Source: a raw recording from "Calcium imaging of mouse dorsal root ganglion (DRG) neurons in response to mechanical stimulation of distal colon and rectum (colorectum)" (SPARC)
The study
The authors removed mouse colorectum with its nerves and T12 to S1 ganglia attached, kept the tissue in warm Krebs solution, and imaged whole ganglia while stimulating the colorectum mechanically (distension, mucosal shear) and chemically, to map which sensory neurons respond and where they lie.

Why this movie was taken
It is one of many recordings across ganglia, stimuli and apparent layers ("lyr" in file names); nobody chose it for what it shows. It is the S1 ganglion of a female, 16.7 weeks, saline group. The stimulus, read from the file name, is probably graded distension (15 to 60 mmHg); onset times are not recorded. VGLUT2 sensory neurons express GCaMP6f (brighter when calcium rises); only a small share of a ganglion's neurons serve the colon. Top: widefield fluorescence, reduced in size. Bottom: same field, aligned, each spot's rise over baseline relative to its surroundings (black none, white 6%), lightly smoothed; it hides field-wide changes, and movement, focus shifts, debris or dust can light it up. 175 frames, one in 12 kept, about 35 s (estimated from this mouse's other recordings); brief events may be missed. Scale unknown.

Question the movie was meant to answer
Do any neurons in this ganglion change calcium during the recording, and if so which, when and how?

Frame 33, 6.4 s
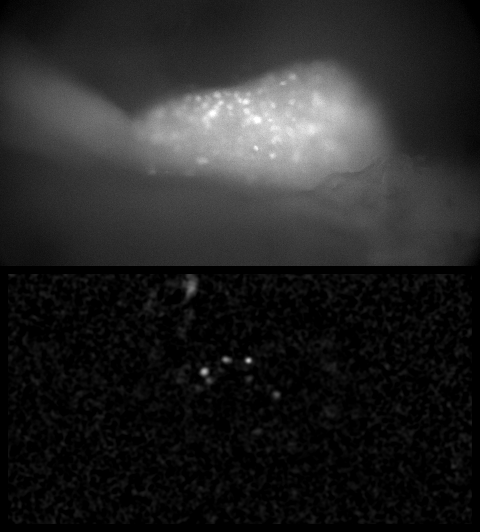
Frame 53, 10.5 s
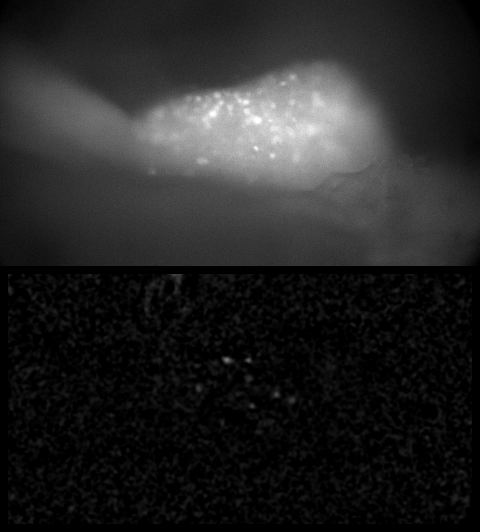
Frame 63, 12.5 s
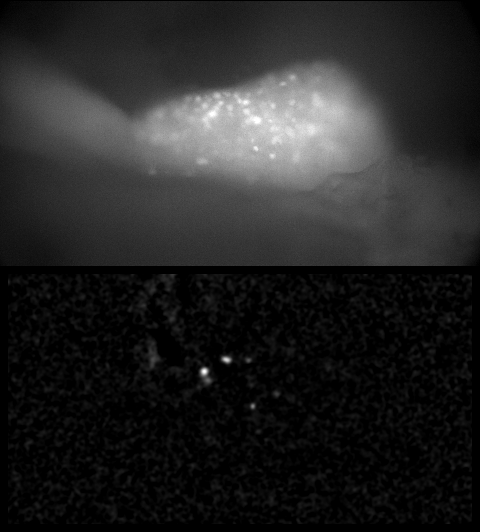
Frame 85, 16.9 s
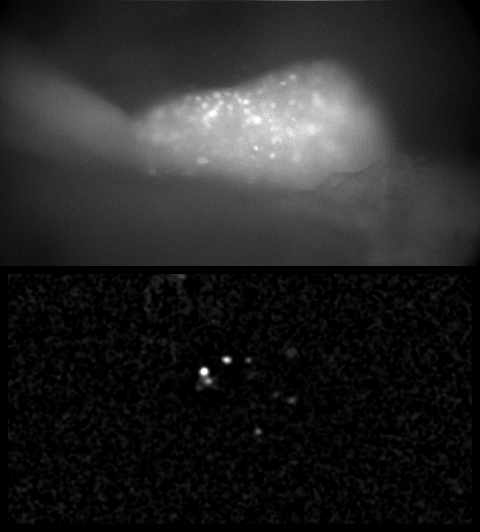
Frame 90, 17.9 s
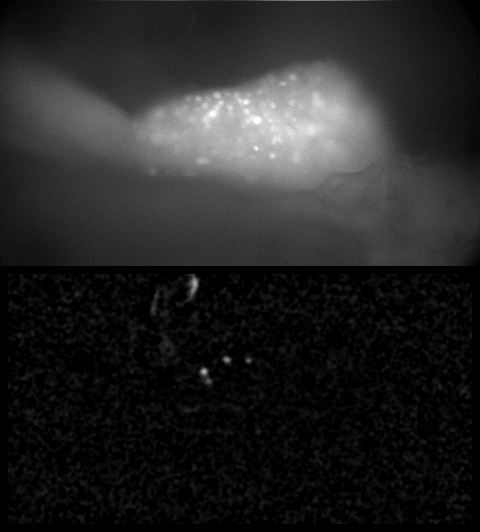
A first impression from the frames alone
The first neuron to respond fades out as the steps rise, then fires through the last release for more than 5 s. Seen: this cell brightens at 5.2 s, before the 6.0 s tissue jump. It answers step 1 strongly and drops out during steps 2 and 3. It is dark for most of step 4, then rises from 29.4 s, about 0.6 s before the tissue springs back at 30.0 s. It peaks near 7% at about 31 s and is still about 3% up at 35.0 s, when nearly every other responder is close to rest. Established: GCaMP6f in these cell bodies usually recovers 1 to 2 s after spiking. Inference: firing probably continued after the stimulus ended. That suits after-discharge following suppression or spike failure at the highest step, a different receptive site, or spontaneous bursting. A simple low-threshold stretch afferent does not explain the dropout and the late rise together.

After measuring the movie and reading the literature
Gut neuron answers first stretch most, later erratically
One sensory neuron answered the first, probably gentlest, bowel stretch more than later ones in all three stretch recordings of this ganglion, but its sinking below resting level in the strongest stretch and its late burst were each seen in only one recording, and the burst began before the pressure was released.

The cell is real. It is a compact spot on the ganglion's edge, visible in the raw fluorescence with or without alignment. It brightens with the first distension, is mostly dark early in the second, active from about 16 to 20.5 s, dark through almost all of the fourth, and rises again from about 29.5 s, staying about 3% up to the end. It exceeds all 64 static bright spots in its active windows.

Much of the first reading fails. The cell does not anticipate the stimulus: the field dims at 4.8 s and the tissue moves by 5.4 s, and in the defocused third recording it is not first. The late rise begins before the release, none of the three earlier releases gives a clear rise, and the one repeat that covers the last release shows none.

The claim that survives is narrow: in 3 of 3 distension recordings of this ganglion, this one cell answered step 1 most. Later steps have no consistent order. It also responded in 2 of 2 shear recordings. All are repeats in one mouse; no other animal was tested. Pressure presumably rose with step number, so adaptation and suppression by pressure cannot be separated.

In this movie the cell ripples about once a second before the stimulus, far above static spots and unrelated to motion or brightness; during most of step 4 the ripple sinks to noise and the level falls below the cell's own troughs. Single spikes are resolvable at such rates, so ongoing firing is a fair inference. But a clear 1 Hz ripple is in 1 of 5 movies, step 4 lies below baseline in 1 of 3 distension runs, and late defocus dims static spots by up to 2%. Lone transients in both shear runs support some unprompted activity.

Could processing have made this? The bottom panel clips negative values, caps at 6% and smooths in time, so it hides the below-baseline fall and blurs onsets; I used the unsmoothed top panel. Keeping one frame in 12 gives about 5 Hz on an estimated clock, so the ripple's rate is uncertain and faster activity, near 4 or 6 Hz, could alias to 1 Hz. Widefield light mixes cells, but the footprint and unlike neighbours argue against bleed-through.

Best account: a shear-sensitive afferent preferring the first distension, with irregular activity of unknown cause. The nearest paper opened, a bladder preprint, mentions rare constitutively firing afferents inhibited by noxious stimuli. What is left as new is one colorectal cell that fits no published class cleanly.

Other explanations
1. Spontaneous slow bursting over a step 1 response. FOR: main-movie peaks near 6, 19 and 31 s, out of step with the 6.5 s pressure cycle; lone transients in shear runs. AGAINST: only three peaks; no similar late epochs in lyr2 or lyr3. About 45% for the 16-20 and 29-35 s epochs.
2. Bowel contraction or local movement at the receptive field. FOR: shear-sensitive cell. AGAINST: nothing recorded. About 25%.
3. Off-response or after-discharge to the last release. FOR: level kept to 35 s. AGAINST: begins before release; 0 of 3 earlier releases show a clear rise; 0 of 1 repeats, though that one is defocused. In lyr2 release 3 gives +1.8%, a point for it. About 10-15%.
4. Adaptation or fatigue as cause of weak later steps. FOR: 3 of 3 runs; short blips at onset of steps 2 and 4. AGAINST: activity returns at 16-20 and 29-35 s. About 45%. Spike failure or depolarising block, about 10%.
5. Focus, motion or bleed-through. AGAINST: compact footprint, shifts under 0.5 px, shift plus linear drift explain 6% of variance, correlation with sharpness -0.09, same result unregistered, correlation with E -0.11. FOR: sharpness falls 5-7% late, and static spots dim, the worst by 2%; one static spot near responder E reached -2.61, below N's -2.46 with the 3 px core. About 5% for the main pattern, 35% for most of the below-baseline depth.

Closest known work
Nearest: PMC13254814 (opened; bladder preprint): 'a fourth class of afferents that exhibits constitutive firing and is inhibited by noxious stimuli was occasionally observed', not studied further. Same: ongoing firing lowered by strong distension, which in N is seen in 1 of 3 runs. Differs: bladder nerve units; the sentence states neither low-pressure excitation nor shear.
PMC6513768 (opened; same lab): same preparation and four classes; single spikes resolved up to 4 Hz; muscular-mucosal cells absent from S1. N is in S1 and responds to shear and to step 1.
PMC7991386 (opened): methods and single-spike calibration; no such cell in the passages read.
PMC3791392 (opened): ongoing calcium discharge in mouse colon afferent endings under maintained stretch; there stretch excites.
Left as new: one S1 cell, responsive to shear and to the first distension but weakly to later ones. Adaptation could make this ordinary.

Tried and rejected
Pre-stimulus lead: rejected; lead order reversed in lyr3. Release-locked discharge: not supported. Steady decline with each step: 0 of 3. Movement or focus as source: rejected for the main pattern, not for all of the below-baseline depth. Ripple as a pump or whole-field pulse: not supported. My earlier wording, a neuron ticking at 1 Hz that strong stretch silences, was too wide for 1 of 5 and 1 of 3 and is withdrawn. The first ripple map had no valid pixels and was repeated. A last search on post-stimulus silence was refused, no searches left. Ripple during the steps of the other movies was not measured.

